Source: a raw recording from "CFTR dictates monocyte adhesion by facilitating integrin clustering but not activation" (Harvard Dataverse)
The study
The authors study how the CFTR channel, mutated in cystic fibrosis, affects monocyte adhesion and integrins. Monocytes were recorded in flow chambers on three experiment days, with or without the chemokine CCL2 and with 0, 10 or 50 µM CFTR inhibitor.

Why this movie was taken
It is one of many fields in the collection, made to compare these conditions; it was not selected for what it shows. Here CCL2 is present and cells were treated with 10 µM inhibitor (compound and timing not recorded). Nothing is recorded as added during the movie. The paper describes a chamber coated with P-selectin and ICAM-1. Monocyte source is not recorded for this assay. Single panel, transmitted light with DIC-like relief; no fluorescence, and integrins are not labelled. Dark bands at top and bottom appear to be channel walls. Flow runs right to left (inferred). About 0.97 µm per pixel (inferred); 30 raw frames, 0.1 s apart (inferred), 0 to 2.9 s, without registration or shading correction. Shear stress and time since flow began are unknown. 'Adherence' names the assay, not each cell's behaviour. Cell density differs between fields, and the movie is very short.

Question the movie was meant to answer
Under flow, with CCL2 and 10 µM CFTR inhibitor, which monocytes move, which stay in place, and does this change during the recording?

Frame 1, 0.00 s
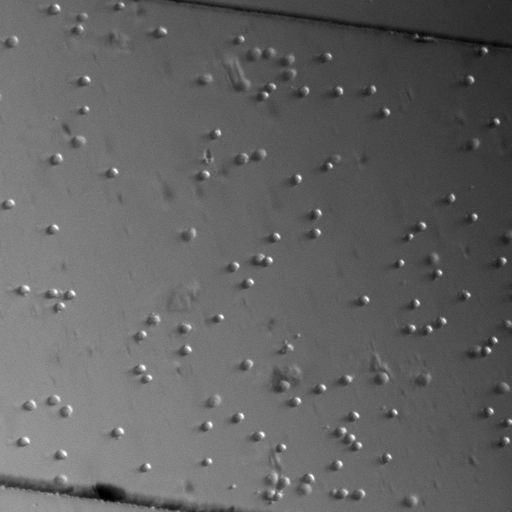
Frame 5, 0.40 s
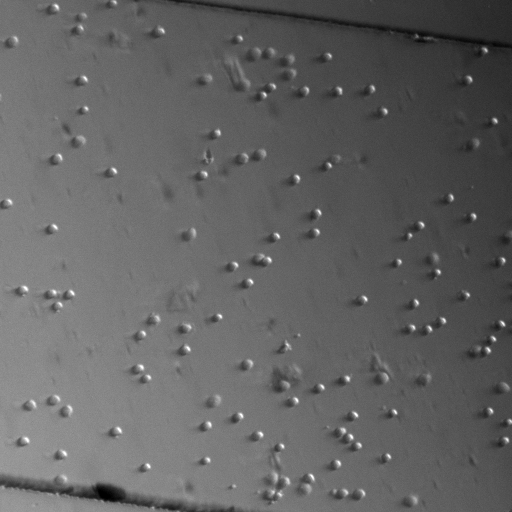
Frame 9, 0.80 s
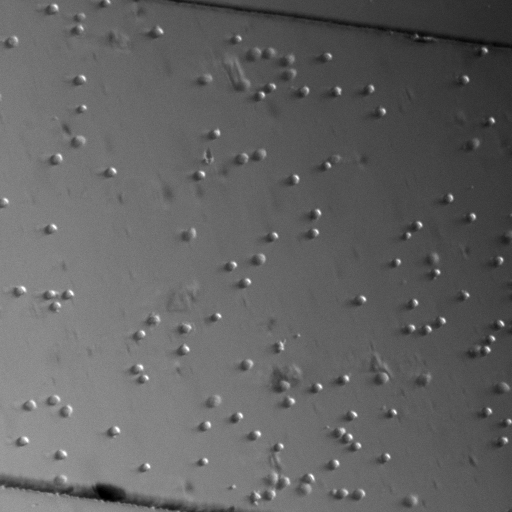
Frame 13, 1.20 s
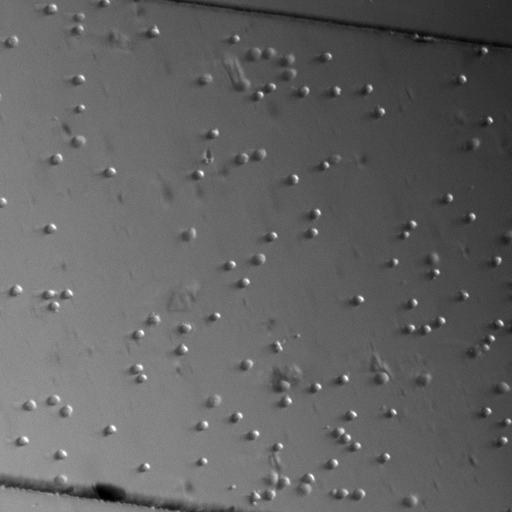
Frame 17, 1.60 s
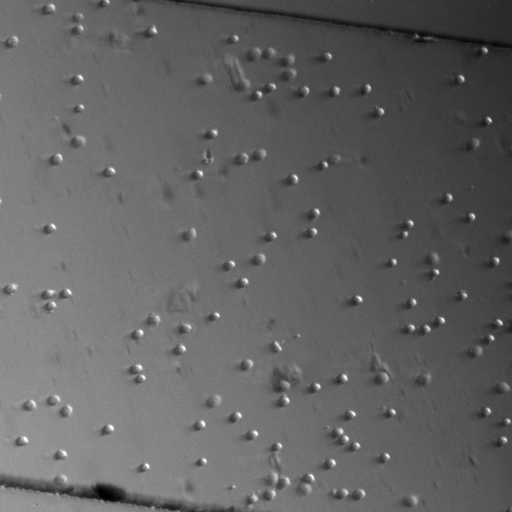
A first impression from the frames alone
Creepers lose their grip when pressed against the upstream side of a held cell. Frames: both monocytes released in view lay on the upstream side of a stationary soft cell. The mid-field one barely advanced before it vanished. A third, irregular cell also let go from the upstream side of a held neighbour, then stopped again just downstream of it. Established: a rolling cell needs new bonds at its leading side, and flow loads the bonds at its rear. Inference: a held cell may act as an obstacle, so the roller cannot form front bonds, is turned or lifted over it, and its rear bonds fail. If so, arrested monocytes would reshape the fate of those arriving behind them, making detachment depend on cell density and not only on integrin state. There are only three events, and crowding alone could give chance contacts.

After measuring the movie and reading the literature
Few rolling monocytes come loose behind touching neighbours
In six 3-second recordings, all four monocytes clearly seen to be swept away appeared to be touching another cell just downstream, but most cells in that position stayed put, and whether the neighbour caused the loss was not tested.

What decides the matter is missing: no recording follows a released cell before it met its neighbour, and no fresh set of movies was available for a contact rule fixed in advance. Cause is therefore untested.

What is seen is sound. Monocytes here hold still or roll leftwards at a few micrometres per second. The field does not drift. In frames 7 and 13 a sharp cell on the upstream side of a soft stationary one is only partly present, and one frame later it is gone. Each leaves as a streak running downstream, and no streak arrives from upstream. The third, irregular cell slips about 20 px and holds again, so it is not a loss.

Tracking six movies gave four clean releases: two here, one with CCL2 and no inhibitor, one with neither. By eye, four of four touched a downstream neighbour. By an automatic 12 px rule it was three of four, and by a narrower 60-degree rule only one of four. Downstream contact made up 582 cell-seconds and no contact 2,876, of which 1,173 belonged to rollers; no release was found without contact. Chance values range from 4e-5 to 0.004 for four of four, about 0.0025 for three of four, and 0.03 to 0.16 for the two outside events alone. The rule was set afterwards and merged cells undercount contact, so these flatter the claim. One further loss belongs to a cascade of collisions. Three of the six movies had no release.

Several measurements go against an obstacle effect. Most touching cells stayed. Isolated cells also slipped. Contact raised rolling speed in three movies and lowered it in three. All four released cells sped up at the end, but in two only slightly. A cell that catches another may simply be the weakly held one, and that alone could explain the pattern.

Could the image itself mislead? The streaks and partial cells come from exposure during one frame and support real departures. But a flat projection cannot prove touch: the two soft holders here may lie at another height. No averaging was used for the raw views; difference images were used only to show streaks.

Loss of front bonds, lifting and failure of rear bonds are inference. Releases occurred with and without CCL2 and inhibitor, so nothing follows about CFTR. The source paper could not be read. The nearest opened work reports tumour cells caught downstream, not upstream, of adherent neutrophils (PMC3281875). What remains new is a count of four, worth testing in the authors' 60 s recordings.

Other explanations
1. Selection, about 0.3: a cell that catches up with another is the more weakly held one, so the neighbour is only a marker. For: the lost cell is the rear one in all 4. Against: no loss found in 1173 cell-s of non-contact rollers. Not excluded.
2. Chance plus a rule fitted afterwards, about 0.2. For: 4 events; outside events alone give 0.028-0.16 and depend on the threshold.
3. Cell-to-cell bond, about 0.07: the rear cell was held by its neighbour and that bond broke. For: outlines overlap. Against: cells crept beforehand. Not separable.
4. Apparent contact only, within rival 2: the soft holders in the 2 main events are less sharp, so they may lie at a different height. Outside-event holders look as sharp as the lost cells, which argues against this for those 2.
5. Knocked off by a passing cell: no incoming streak in the 2 main events; plausible for the cascade in field 9. About 0.03.
6. Focus or tracking artefact for the loss itself: rejected by partial presence and exit streaks in 4 of 4.

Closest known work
Nearest opened: PMC3281875. It cites that moving tumour cells tend to be captured on the downstream side of an adherent neutrophil, not upstream or lateral, and studies flow around colliding and detaching pairs. Same: outcome depends on the side of an adherent cell. Different: tumour cells caught from flow; no release rate for rollers by contact.
PMC4928115 (opened): breaking a rear tether makes a rolling neutrophil jump forward. Same: fits slips of isolated cells. Different: no neighbours.
PMC13685610 (opened by keyword): same group; integrin clustering, no neighbours.
PMC7013535 and PMC3656870 (seen in search only; not opened): single-cell detachment model and monocyte tethers.
Left as new: only the count, 4 of 4 clean losses behind a downstream neighbour. Searches covered open titles and abstracts only.

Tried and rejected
The streak-origin detector was too noisy to count releases. Losses were therefore found from track ends (at least 5 frames, strong signal) and jumps, then viewed; track ends within the first 4 frames were listed but not all viewed, and weak cells were not searched, so isolated losses could have been missed. Front-versus-rear comparison within pairs was dropped, because pairs form with the more mobile cell behind. Stalling before release was rejected. A suspected third main-movie release at (108,4) was a cell leaving through the top edge.

